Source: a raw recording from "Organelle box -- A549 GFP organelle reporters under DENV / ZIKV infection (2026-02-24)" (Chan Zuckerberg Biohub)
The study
Live A549 human lung adenocarcinoma cells, each well carrying one GFP-tagged organelle marker, were imaged in 3D every 6 h on a spinning-disk confocal, either uninfected (two wells) or infected with dengue or Zika virus. The collection allows organelles to be compared across these conditions.

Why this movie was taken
It is one of 17 uninfected control fields with this marker, from well B4; fields of one well may overlap and are not independent replicates. Two grey panels show the same field. Left: GFP-tagged ATG101, a marker for autophagosome formation sites, as a maximum projection that may not span the cells' whole depth, reduced in size, gamma 0.7, fixed contrast; the brightest parts can saturate. Right: label-free phase reconstructed from brightfield, one plane. There are only 4 frames, at 0, 6, 12 and 18 h after the first; the archive says only that filming began a few hours after virus was added to the infected wells. Scale 0.352 µm per pixel. Cells can move, divide or detach unseen between frames. Bleaching, drift and focus were not corrected. The field was not chosen for what it shows and may be uneventful.

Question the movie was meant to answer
In uninfected cells, how is the ATG101 signal distributed, and do it, the cells' shape or their number change over 18 h?

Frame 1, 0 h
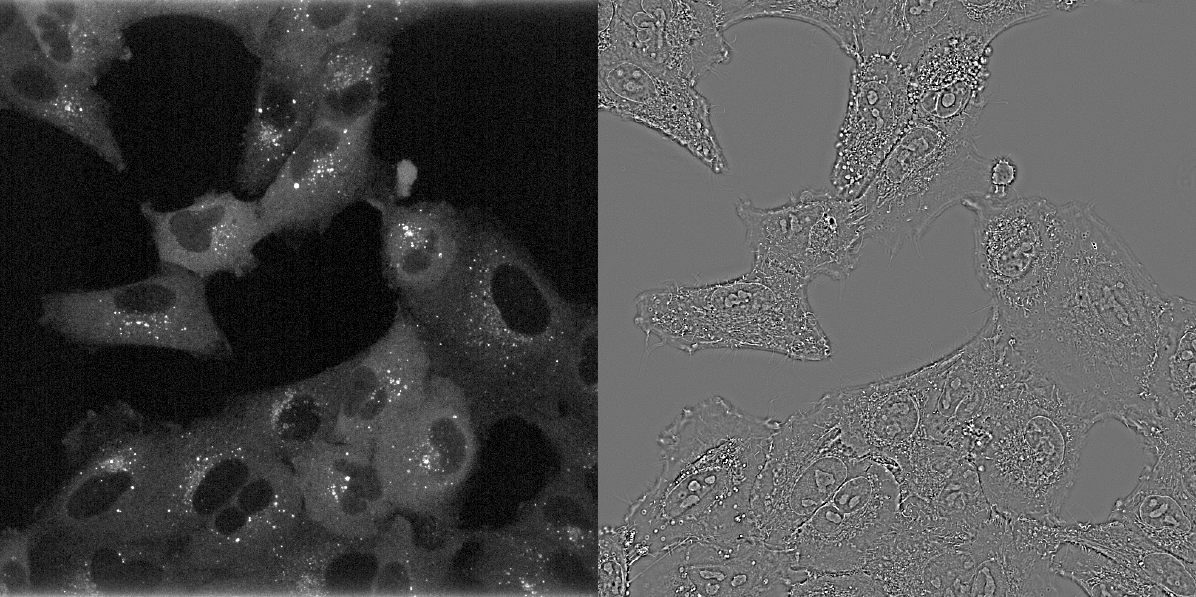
These uninfected A549 cells are expected to run basal autophagy, the continual enclosure of worn-out cytoplasm in membranes for delivery to lysosomes; this marker reports only the machinery that starts it, not the flux. ATG101 binds ATG13 and, with ULK1 and FIP200, forms the initiating complex. In other work, mTORC1 restrains the complex in well-fed cells, leaving most of it dispersed in cytosol; starvation or stress gathers it into puncta on the ER, where phagophores form, and ATG13 puncta there last only about 3 min (PMC7138195). Frames 6 h apart therefore cannot follow single initiation events, only the population's balance between dispersed and punctate pools. This field supplies the baseline against which dengue- or Zika-driven changes can be judged.

At the start, ATG101 fills the cytoplasm diffusely and is lower in the nuclei, while most cells also hold puncta, often clustered beside the nucleus. Some may be active initiation sites, but the largest, brightest ones could instead be tagged-protein aggregates or autofluorescent lysosomes; one marker cannot separate these. Diffuse signal differs between neighbours, probably through expression level or cell thickness. The cells are flat, spread and interphase-like, with nucleoli visible, forming a patchy sheet with open space to migrate or divide into. Some nuclei are already lobed or paired, including one two-part nucleus in the lower sheet, and two upper cells carry beads along their edges. One small, rounded, evenly labelled body beside the sheet is probably a dying cell or shed fragment.

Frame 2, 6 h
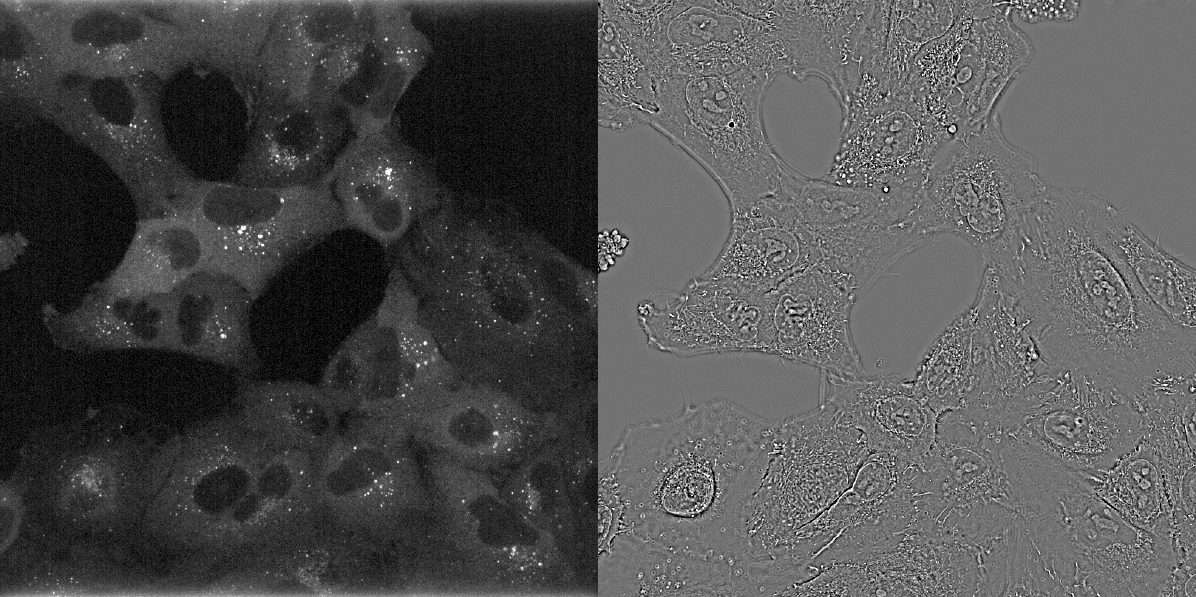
The cells keep their basal autophagy pattern while the sheet spreads and probably grows. ATG101 remains mostly diffuse in cytoplasm, with juxtanuclear puncta in most cells and no general shift toward puncta, so nothing here suggests a starvation-like response. A cell that appears to have moved up beside the upper cluster still has a bright punctate cluster; these need not be the same puncta, though long-lived aggregates or lysosomes could persist this way.

The cells have migrated and flattened into open space, joining the upper groups around enclosed gaps. Where one elongated cell with a single nucleus lay at the left, two lobed nuclei now sit side by side, both low in ATG101. That probably reflects an unseen division, since newly reformed nuclei are often lobed, although failed cytokinesis or an incoming neighbour remains possible. Both sides hold puncta. The small rounded body is gone from its earlier place, and a granular clump, probably debris, has appeared at the left edge.

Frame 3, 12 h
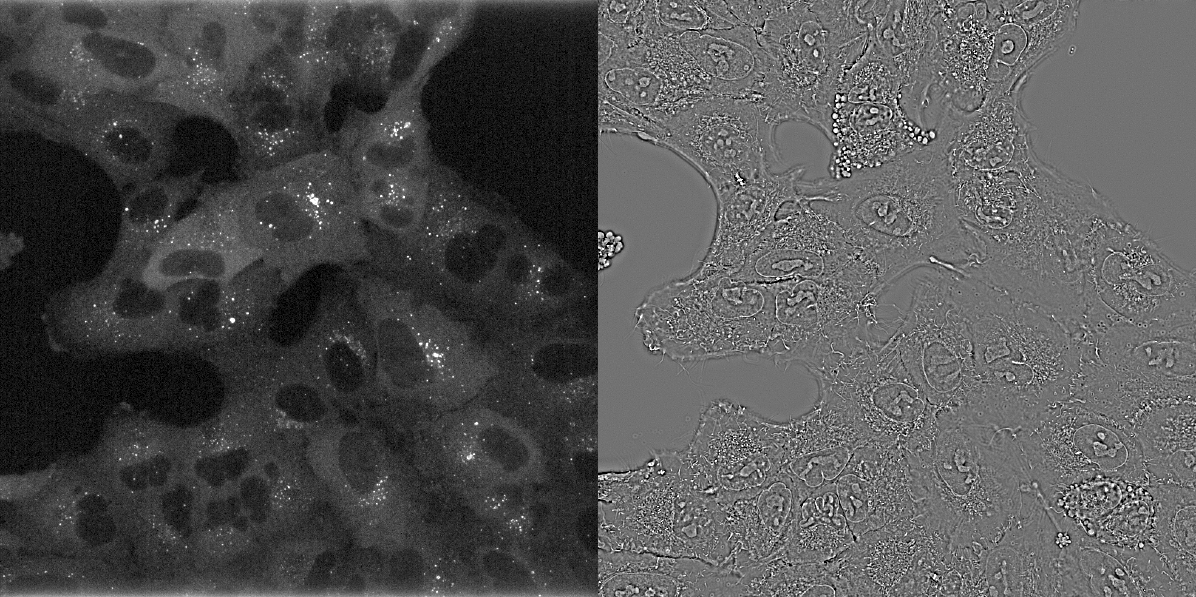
The A549 sheet is closing its gaps while several cells have probably divided unseen. Cells have spread into the upper and middle enclosed spaces, narrowing the middle one to a slit, and clearly more nuclei occupy the field, probably through both division and immigration. In the lower left, where a large smooth nucleus lay beside a two-part one at 6 h, about five smaller, lobed nuclei now crowd together, a pattern that fits recent division of those neighbours. The paired nuclei at the left have become smoother since 6 h, though still lobed, as expected if daughter nuclei expand and round out after reforming. Beside the upper group, two nuclei lie close together, each with its own ATG101 cluster, but the cell there already had a two-part nucleus at 6 h, so an incoming neighbour is as likely as a division.

ATG101 remains mainly cytoplasmic with juxtanuclear puncta, so crowding has not visibly recruited it further. Two cells look coarsely granular in phase, and each now shows two nuclei with separate puncta clusters. The upper one had a single nucleus and smaller edge beads at 6 h; its beads are now large. They may be blebs left from division, lipid droplets or vacuoles. The puncta do not outline the beads, which gives no sign that these are initiation sites.

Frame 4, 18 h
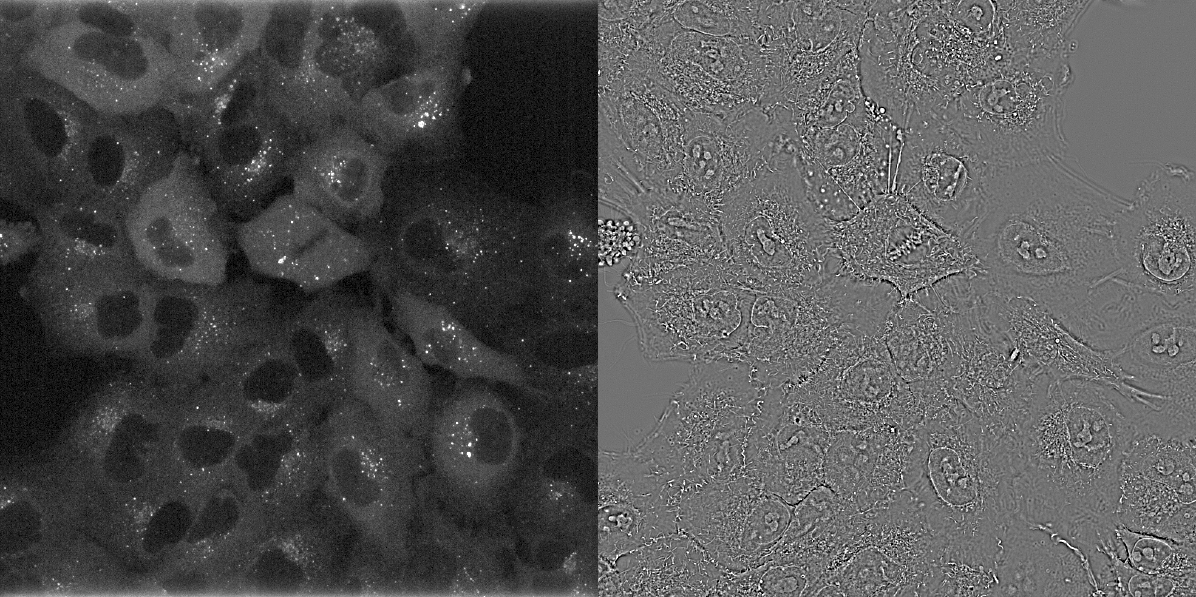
At least one A549 cell is now visibly dividing, the first direct evidence that proliferation helps fill this sheet. In the central, angular cell, ATG101 spreads through the whole cell except a narrow bar, matched in phase by a textured bar flanked by clear, organelle-poor zones. That is most likely a metaphase plate seen edge-on within its spindle, with the nuclear envelope gone and the chromosomes excluding the protein. The cell stays angular rather than fully rounded. Its puncta, a few tens, are scattered around the spindle rather than juxtanuclear, probably because mitosis disperses the organelles normally gathered there. In other cells ATG13 puncta formation is repressed in mitosis (PMC7138195), and ULK1 and ATG13 are diffuse in mitotic HeLa cells, although that study argues CDK1 promotes mitotic autophagy (PMC7282624). So many bright spots here may well be persistent aggregates or lysosomes rather than initiation sites.

Neighbours have covered the former enclosed gaps and advanced into the open space at the left and right, leaving narrow clefts around the mitotic cell. Most interphase cells keep diffuse ATG101 with juxtanuclear puncta, so 18 h of growth brought no general recruitment. Where the upper beaded cell lay, two separate nuclei each have their own puncta cluster and only a short row of beads remains, which suggests that it divided and its edge largely smoothed. The lower granular cell is no longer recognisable; whether it recovered, moved or detached is unknown.

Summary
ATG101 works with ULK1, ATG13 and FIP200 to start autophagosome formation. In other work, this complex is mostly dispersed in fed cells and gathers into short-lived puncta on the ER when activated; ATG13 stays there about 3 min (PMC7138195). From 0 to 18 h, the A549 cells keep a largely cytoplasmic pool, low in nuclei, with puncta often clustered beside the nucleus. This is compatible with basal autophagy, although one marker cannot separate initiation sites from tagged aggregates or autofluorescent lysosomes.

Meanwhile the cells build a more continuous sheet, from roughly three-fifths to nine-tenths of the field. At 0 h they form a patchy layer with wide open spaces. By 6 h they have bridged these into enclosed gaps, which narrow by 12 h and are covered by 18 h apart from small clefts. Migration and spreading contribute throughout. Single nuclei replaced by smaller, lobed pairs or groups at 6 and 12 h suggest unseen divisions, and a probable metaphase cell at 18 h supports proliferation. Its ATG101 is diffuse with scattered puncta, whereas its interphase neighbours keep their earlier pattern.

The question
The movie partly answers it. All four frames show mainly cytoplasmic ATG101 with juxtanuclear puncta, differing in brightness and number between cells, and no shift toward puncta. Detectable puncta rise from about 740 to 930 as the sheet grows, so their number per nucleus changes little. Their density per cell area falls by about a quarter, mostly by 6 h; two other uninfected fields, one from each well, fall similarly over 18 h. Cell spreading could explain this, but bleaching, focus, saturation and incomplete depth cannot be excluded. Six-hour gaps also miss the birth and loss of individual sites.

Cells change position and fill gaps, clearest between 0 and 18 h; most remain flat. Visible nuclei rise from the mid-twenties to the mid-thirties by eye, mostly between 6 and 12 h, but immigration, lobed nuclei and cut-off edge cells prevent an exact cell count or division rate. One field cannot represent all uninfected cells.

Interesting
1. The probable metaphase cell at 18 h keeps a few tens of ATG101 puncta, scattered around its spindle. They could be inherited aggregates or lysosomes, or initiation persisting in mitosis; published work disagrees on whether CDK1 represses (PMC7138195) or promotes (PMC7282624) mitotic autophagy. Metaphase is likely; the puncta's identity is unknown. Imaging every minute with DNA dye, FIP200, WIPI2 and LAMP1 would separate these.

2. Lobed or closely paired nuclei occur from 0 h and are most striking at 6 and 12 h. The left pair replaces one smooth nucleus by 6 h, then grows and smooths through 18 h, as expected of daughters; the lower-left group also looks smoother by 18 h. Failed cytokinesis or stable irregularity in this cancer line could explain others, including the two-part nuclei at 0 h. Confidence is moderate for the left pair and low elsewhere. Nuclear and membrane markers with frames every 10 min would show each nucleus's origin.

3. An upper cell is beaded at 0 and 6 h with one nucleus, carries its largest beads at 12 h with two, and leaves a short bead row beside two separate nuclei at 18 h. A second granular cell at 12 h also has two nuclei. Blebbing around division would fit the 12 h peak, but beads precede it, so vacuoles or lipid storage remain possible. Identity across frames is probable, not certain. BODIPY, membrane and death dyes, with faster imaging, would distinguish them.

